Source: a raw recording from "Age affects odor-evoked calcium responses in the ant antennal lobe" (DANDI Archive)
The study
The authors image odour-evoked calcium in the antennal lobe of living clonal raider ants (Ooceraea biroi) and ask whether odour coding differs between young, nurse-like workers (about two weeks old) and older, forager-like workers (about two months old). Ants received one of five general odorants, two alarm pheromones or paraffin oil solvent; odours were used at 3% or 48%.

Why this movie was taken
It is one of many recordings in that collection, not chosen for what it shows. A 60-day-old line B worker was given 48% isopropanol, a general odorant, triggered from 2.4 to 7.4 s. GCaMP6s in Orco-positive olfactory sensory axons reports calcium in the glomeruli of the right antennal lobe (up lateral, right anterior, though the picture may be rotated or mirrored). Top row: mean of 4 planes 25-70 µm deep; bottom: 4 planes 85-130 µm deep. Left: fluorescence; right: dF/F against the first 3 volumes (dark grey no change, brighter a rise, black a fall). Two-photon, 40 volumes 1.21 s apart, 0 to 47.18 s; 0.385 µm per pixel. Only 8 of 33 planes are used, so some glomeruli are missed. Planes are aligned in x and y only: depth shifts can cause flicker or mottling, and bleaching slow dimming.

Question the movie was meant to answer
Does calcium in this older ant's antennal lobe change around the isopropanol stimulus, and if so where, when and for how long?

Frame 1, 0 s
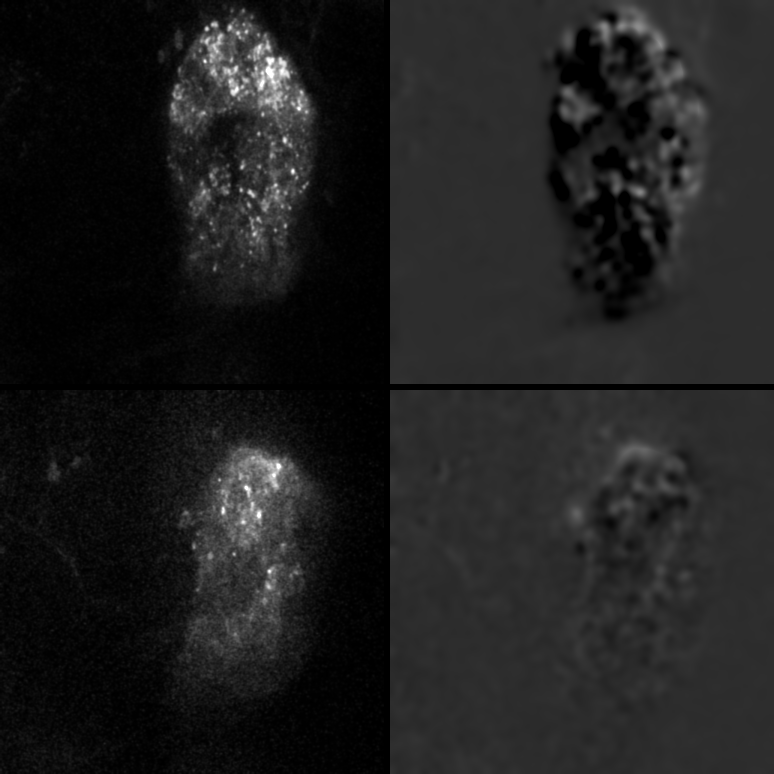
The axon terminals of olfactory sensory neurons fill this ant's right antennal lobe, the first relay for smell. Each neuron's cell body sits in the antenna, where an odorant receptor paired with the co-receptor Orco turns odour binding into spikes. In insects generally, axons sharing a receptor converge on one glomerulus, and spikes open calcium channels in their terminals, releasing transmitter onto projection neurons and local interneurons. Those partners are unlabelled here, so GCaMP6s reports only the sensory input. Isopropanol, due several seconds from now, will test which glomeruli its receptors feed, and for how long, in a forager-aged worker.

For now the lobe is in its pre-odour state. Resting GCaMP6s outlines a dense, punctate neuropil in the shallow planes, probably bundled axons and terminal swellings, strongest toward one end and around a dimmer core; the deeper neuropil is fainter and more diffuse, partly because tissue scatters light. The strong light-and-dark mottling of the shallow dF/F cannot be an odour response. Its fine, paired rises and falls suggest that the tissue sat at a slightly different position or depth in this volume than in the next two baseline volumes, so small early changes there deserve caution. The deeper lobe is much steadier.

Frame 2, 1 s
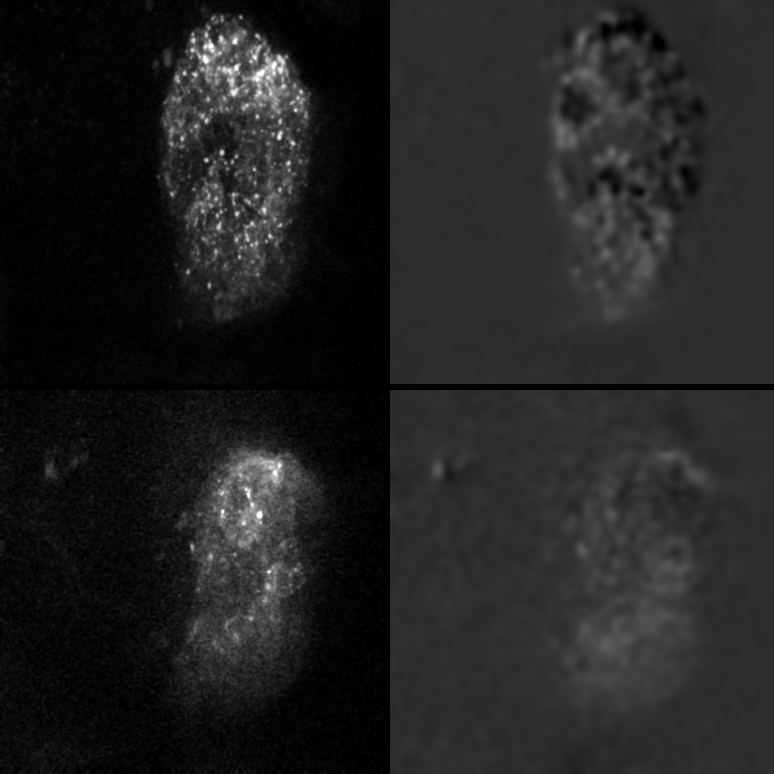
The sensory axon terminals are still at rest, with isopropanol more than a second away, and nothing here looks like calcium entering particular glomeruli. The brain itself has probably moved. The shallow neuropil now shows a different set of puncta, and its dimmer end fills in with fine bright spots that were faint or absent one volume ago. Much of its dF/F pattern reverses too: that end goes from falls to modest rises, while the opposite end darkens along its margin. Puncta exchanged across the whole lobe suggest that a slightly different layer of axons is in the imaged planes. In a living ant, gut or muscle contractions or haemolymph pulses could push the brain this way, though none is visible here.

The deeper terminals change less, with a weak, diffuse rise toward the same end. Spontaneous spiking cannot be ruled out there, but the shared direction favours movement. A convincing odour response will need to exceed this and hold its place over several volumes.

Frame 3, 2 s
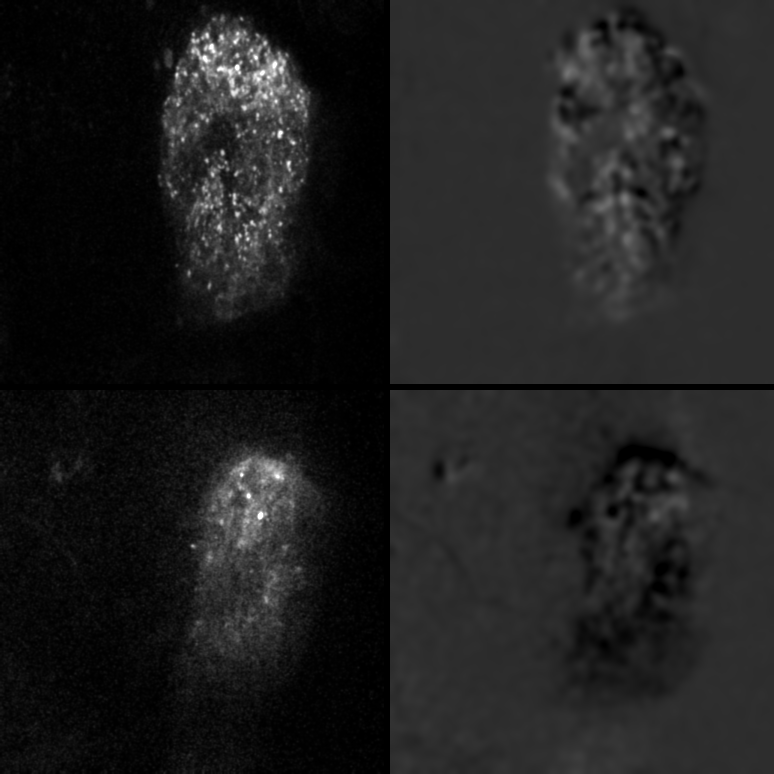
The sensory axons show no convincing odour response as the isopropanol trigger begins, and part of the brain is probably still moving. The odour must still travel to the antenna, open receptor channels and drive spikes along the axons, so little or no evoked calcium is expected yet.

The deep terminals lose signal, about a fifth of the lobe's fluorescence in one volume: the band along one margin, puncta along the lobe's side and the diffuse neuropil at the opposite end all dim, while a small patch of interior brightens slightly. Odours can suppress sensory neuron firing, but suppression would not explain why labelled tissue outside the lobe changes too; a shift in depth would. The shallow axons, by contrast, keep nearly the same puncta and the same mild rises and falls as one volume ago. Planes within a volume are scanned one after another, so a brief movement can catch the deep planes and miss the shallow ones.

This volume also belongs to the baseline, so the deep falls partly mirror the small rises before it. The deeper lobe is therefore less steady than I first judged, and weak later rises there could partly reflect this displaced baseline.

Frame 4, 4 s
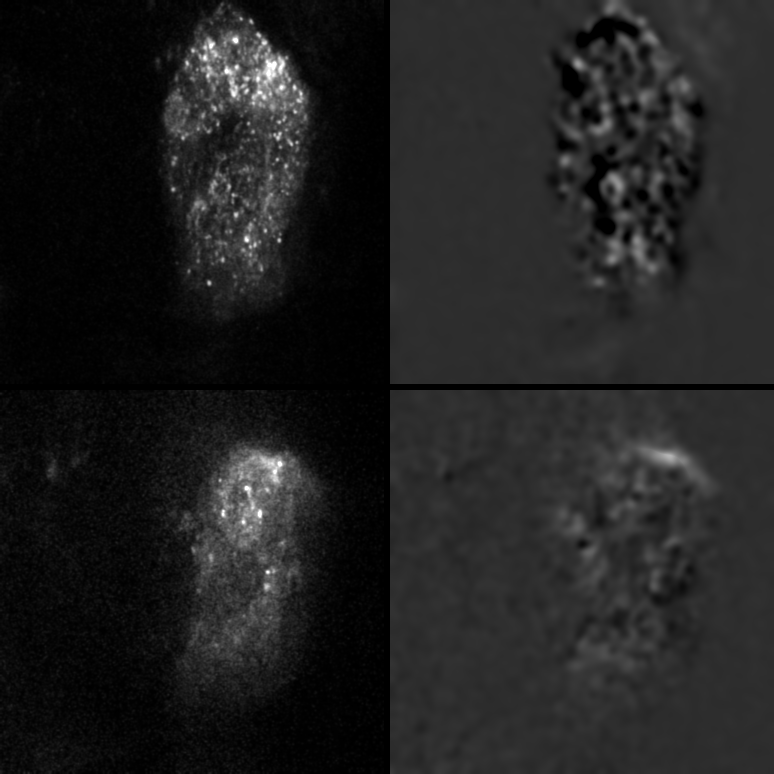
The sensory axons could be receiving isopropanol by now, about 1.2 s after the trigger, but no glomerulus shows a response that can be separated from brain movement. In the deep neuropil, the margin that dimmed one volume ago now carries a thin, arc-shaped rise, and the falls at the opposite end give way to a weak, patchy rise. Calcium entering terminals there is possible, but the rise hugs the lobe's edge rather than filling a rounded glomerulus. The deep lobe's outline and puncta have also changed, and the labelled tissue outside it has shifted again, so a return or overshoot of the earlier displacement is more likely.

The shallow axons show their strongest mottling since the first volume, with marked falls along the same end and beside the dim core. Because puncta are exchanged throughout, these falls are weak evidence for odour-driven inhibition. Whether the deep arc persists through the remaining stimulus will be the test.

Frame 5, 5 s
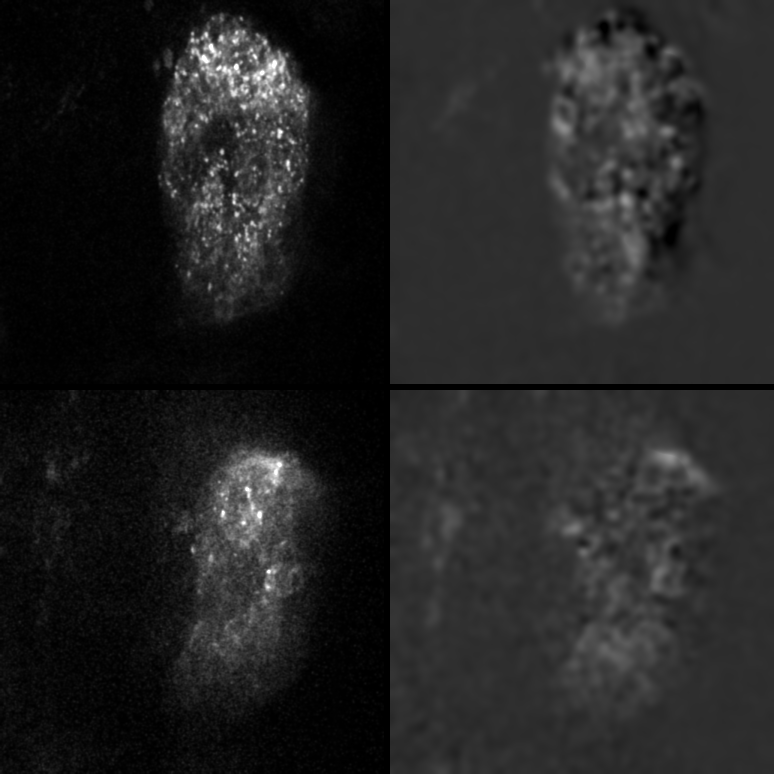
Labelled fibres beside the antennal lobe now brighten at both depths, about 2.4 s after the trigger, while the glomeruli themselves give only hints of a response. The fibres' pattern is branched and thread-like, and the same tissue brightens at this time in two other recordings of this ant, one with isopropanol and one with ethanol, in which the lobe is nearly still. A calcium signal evoked by the odour or the puff is therefore likelier than displacement, though the identity of these fibres is unknown.

Inside the lobe, the shallow axons have come back almost to their position at 2 s, and a small site on one flank is slightly brighter than in either of the two preceding volumes at that position. That could be the first calcium entering one glomerulus's terminals, but it is still within the range that movement produces.

In the deep neuropil, the diffuse rise at the end opposite the arc is broader and more continuous. Its fluorescence only regains its 1 s level, so it is better explained by the end having dimmed during the baseline than by several glomeruli filling with calcium. A small ring of puncta is visible at the deep lobe's side, probably the rim of a glomerulus; it is no brighter than at 1 s. The deep arc persists but still follows the lobe's edge, so lasting has not made it more convincing.

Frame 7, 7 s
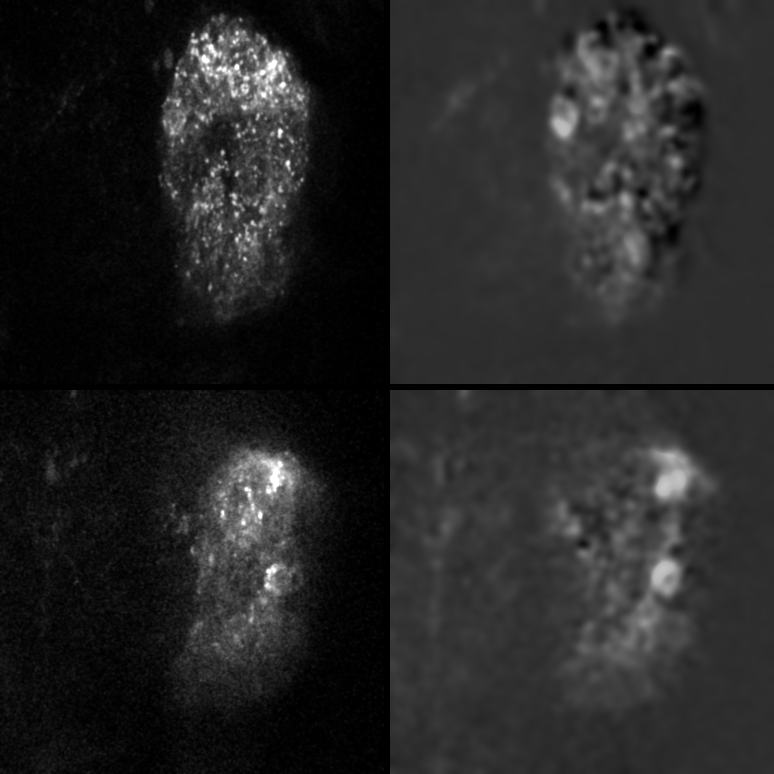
A few glomeruli now respond to isopropanol: their sensory terminals are filling with calcium, the clearest change so far and one that movement does not easily explain. Three compact, rounded sites brighten over two volumes. One, perhaps a touching pair, lies just inside the deep arc; another overlaps the inner side of the ring of puncta; the third sits on the shallow lobe's flank. Each is faint or partial about 3.6 s after the trigger and strong by 4.9 s, in fluorescence as well as dF/F, while the surrounding mottling largely keeps its pattern. Probably, axons carrying receptors sensitive to isopropanol are firing together. Odour delivery, the gradual build-up of calcium and GCaMP6s's slow rise could all contribute to the delay.

The response is sparse, with most of the imaged neuropil showing no comparable rise. The diffuse deep rise has barely strengthened. The arc remains ambiguous, because it preceded the glomerulus beneath it and could reflect displacement. The fibres beside the lobe reach their brightest over these same two volumes, so whatever drives them starts slightly before the glomerular response.

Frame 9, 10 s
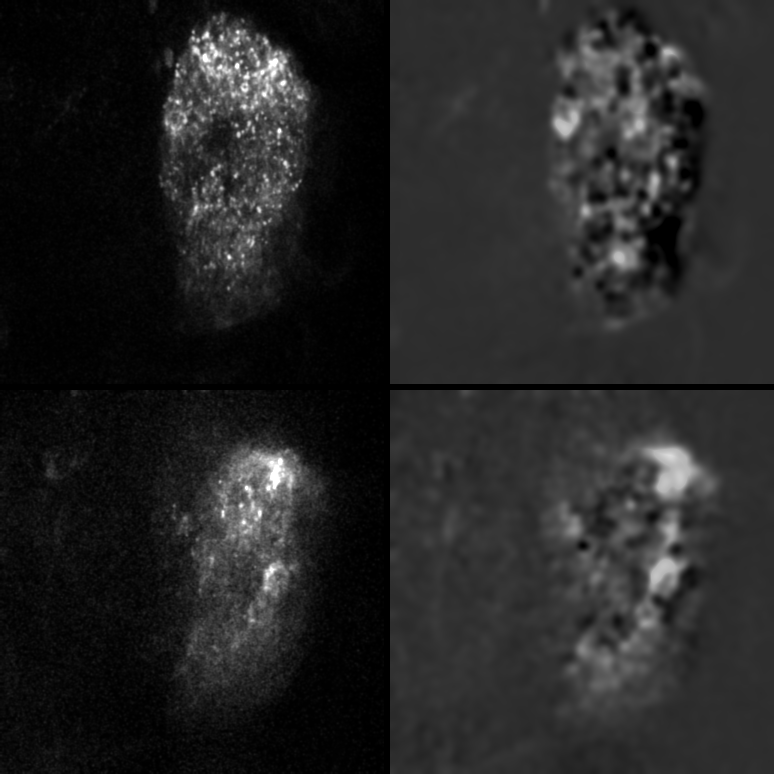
The isopropanol-responsive axon terminals stay loaded with calcium after the stimulus ends at 7.4 s. About 1.1 s after the odour should stop, all three sites are as strong as before, and the one at the ring is slightly fuller, so the response outlasts the trigger. Lingering odour at the antenna, continued receptor firing, slow calcium clearance and the slow decay of GCaMP6s could each contribute, and the reporter cannot separate them.

A smaller rise has also grown between the two deep sites, reaching about 1.8 times its baseline fluorescence, well above the neuropil around it. It may be a fourth, more weakly driven glomerulus, or part of one grazing the imaged planes. The fibres beside the lobe, in contrast, are already dimming.

By 2.3 s after offset the three main sites persist but look altered: the shallow flank glomerulus is notched, the ring glomerulus is less round and its outer rim has faded, while the glomerulus beneath the arc merges with a brighter arc. The brain has probably shifted again, because shallow mottling coarsens and deep falls appear beside the ring in the same volume. The partial losses are therefore weak evidence for recovery, and the brighter arc could be more calcium or displaced tissue.

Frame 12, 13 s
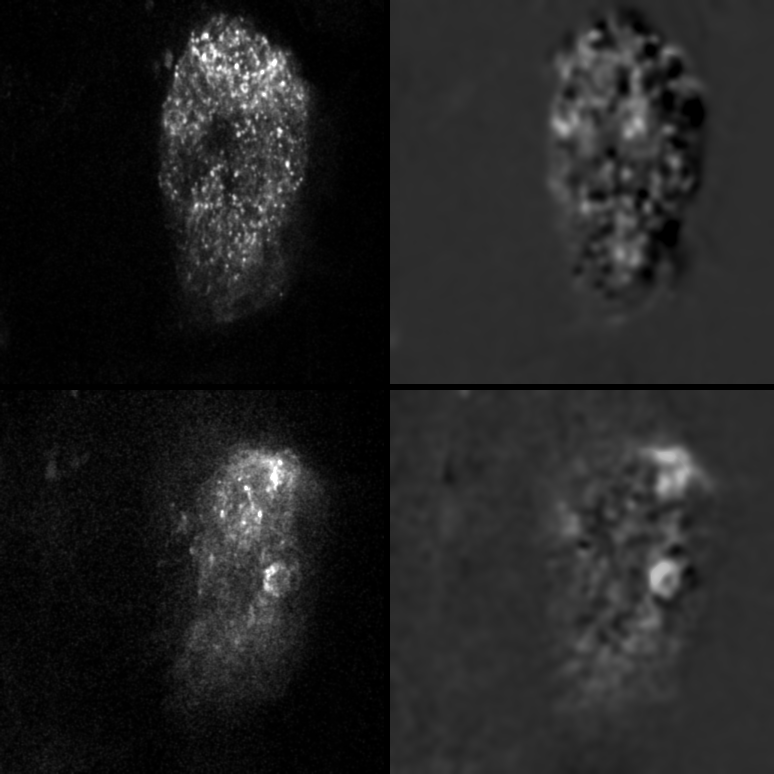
The responding axon terminals are beginning to clear their calcium, 3.5 to 5.9 s after isopropanol should have stopped, but not in step. The shallow flank glomerulus fades volume by volume to a weak, broken rise, and the smaller rise between the deep sites shrinks quickly too. The site beneath the arc dims more moderately and splits into two small spots below a thinner arc, supporting a touching pair. The ring glomerulus stays strong. Because the mottling now holds nearly the same pattern, these declines are better evidence of recovery than the earlier notch was. Probably, firing has slowed and pumps are removing calcium, with GCaMP6s lagging. Lingering odour, or receptors that differ in sensitivity or shut-off, could explain the unequal persistence.

The ring's outer rim returned within one volume, confirming that its loss was displacement. Its rise is strongest around a dimmer centre, as if the sensory endings were concentrated in the glomerulus's rim. The diffuse deep rise has largely faded, though some of that is probably the brain settling. The fibres beside the lobe have returned almost to baseline.

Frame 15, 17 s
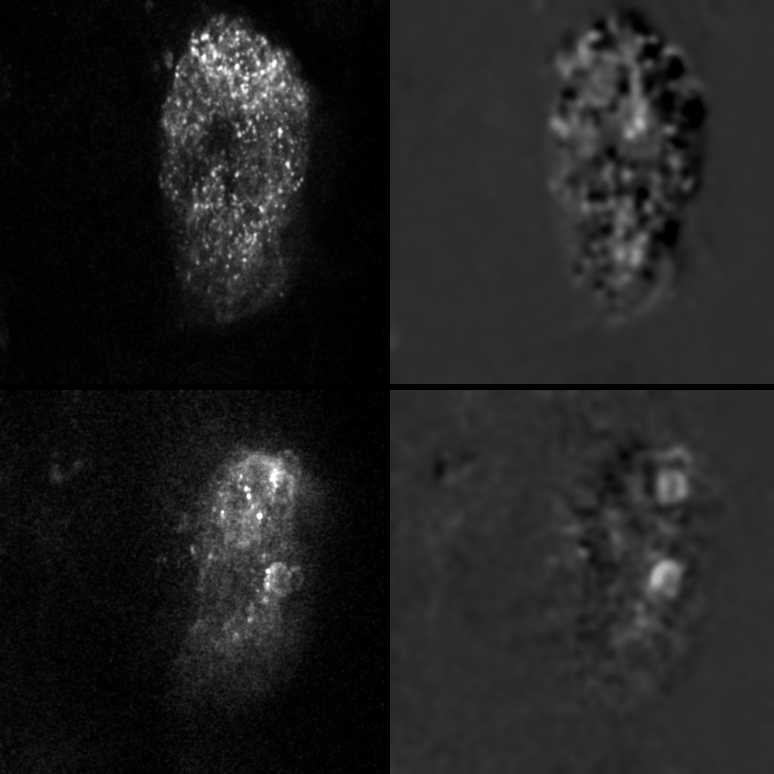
Two glomeruli still hold calcium in their sensory terminals about 9.5 s after isopropanol should have stopped. The ring glomerulus stays strong through 15.7 s, then becomes a slightly weaker crescent, and the one beneath the arc remains a modest rounded rise. GCaMP6s usually dims within a few seconds once calcium falls, so sensor lag alone probably cannot explain this. Lingering odour, continued firing or slow calcium clearance remain possible. The shallow flank site stays weak, suggesting its recovery is further along.

A deep displacement in the last volume separates these responses from earlier artefacts. The diffuse rise at the opposite end regrew, then largely vanished within one volume as the arc collapsed, falls spread along the opposite margin and labelled tissue outside the lobe changed. Both were therefore probably mostly displacement. With the arc reduced, the site beneath it shows two bright sides around a dimmer centre, so my "touching pair" may instead be one glomerulus with a labelled rim.

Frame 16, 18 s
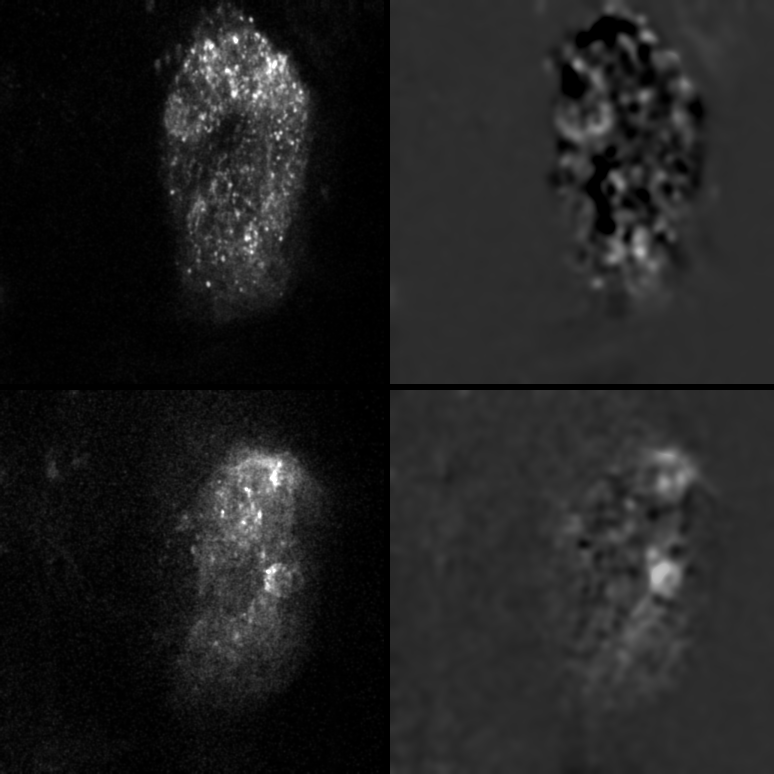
Both deep glomeruli still hold calcium in their sensory terminals about 10.7 s after isopropanol should have ended, while the brain makes one of its largest jumps so far in the shallow planes only. There the axon puncta are exchanged throughout, the dim core widens, and deep falls open at one end and along the core's side. A rounded, punctate glomerulus comes into view on the responding flank, with a cup-shaped rise. The shallow lobe now sits almost where it did at 4 s, before any response, and the same rounded glomerulus with a fainter cup was visible then. Most of the cup is therefore a matter of position, but the glomerulus is about 20% brighter than at 4 s, so some calcium may linger in its terminals.

The deep planes have instead recovered from their shift one volume ago, and they too closely match 4 s. Against that volume the ring glomerulus is about 70% brighter and the site beneath the arc about a third brighter, although the latter looks patchy and blends with the returning arc. The neuropil as a whole shows no such excess, so displacement is a poor explanation for either. The diffuse rise at the opposite end returns with the arc, again fitting movement.

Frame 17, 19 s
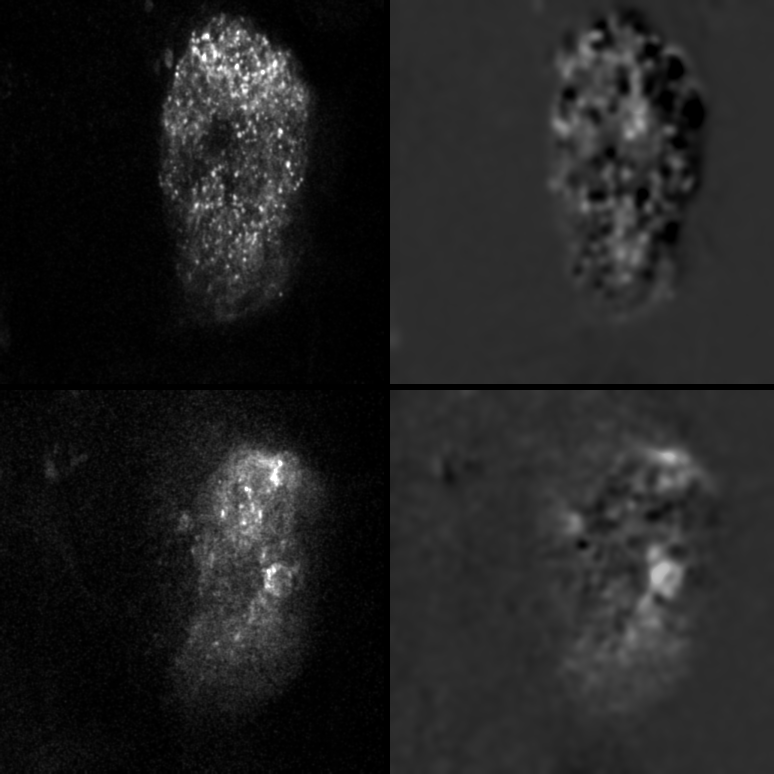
The ring glomerulus keeps its compact rise almost unchanged about 12 s after isopropanol should have ended. The deep planes have hardly moved in the last two volumes, so its steadiness now fits sustained terminal calcium, though what sustains it remains open. Beneath the arc, the glomerulus is slightly weaker but still raised, while the arc sharpens and the diffuse rise at the opposite end spreads, again pairing those two with movement.

The shallow lobe rebounds from its large jump, and the cup-shaped rise shrinks within one volume. Calcium cleared from a firing glomerulus should fade over several volumes in GCaMP6s, so this supports reading most of the cup as position. The rounded glomerulus itself loses definition, the dim core shrinks, and the deep falls at one end and beside the core give way to falls along the opposite flank. The shallow axons have returned to where they lay just before the jump, which is not quite their baseline position, so the remaining shallow rises are not convincing new firing.

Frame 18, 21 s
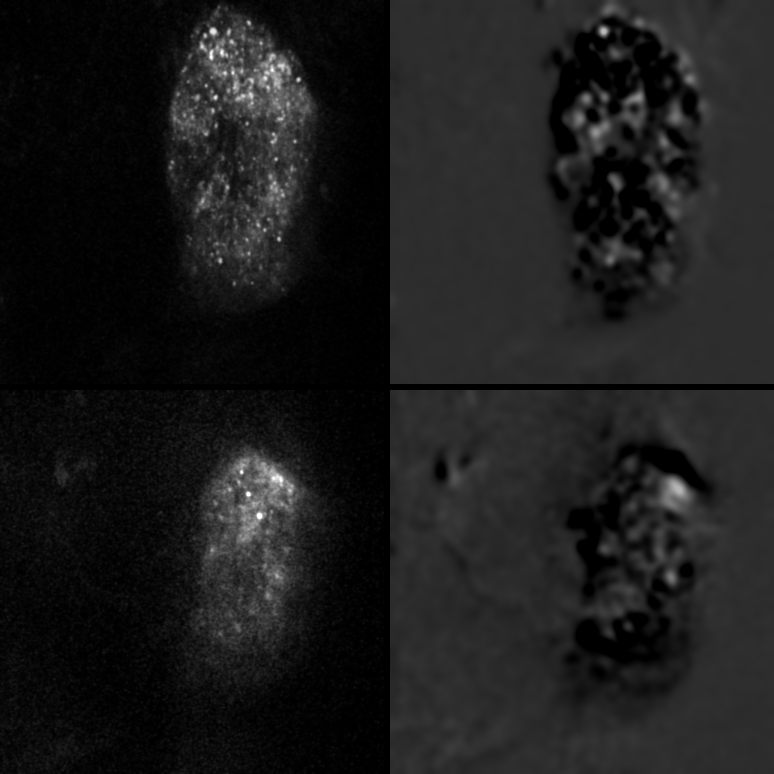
The brain lurches into a new position, the largest displacement so far, and this hides the odour response rather than ending it. The deep ring glomerulus, strong for more than 10 s, is lost within one volume, leaving only a small spot of raised signal among falls. Its labelled outline goes too, and the deep lobe looks narrower and its far end dimmer, so its terminals have probably left the imaged planes. Calcium clearance would not also shift the labelled tissue outside the lobe or darken so much of the shallow neuropil.

The arc flips to a deep fall, confirming that it tracks the lobe's edge. Just inside it, the glomerulus shows a compact, two-banded rise about 13 s after isopropanol should have stopped, with about the same fluorescence as one volume ago. That could be lingering calcium or bright edge tissue shifted inward. The ring's return, if it comes, will show whether its calcium outlasted the lurch.

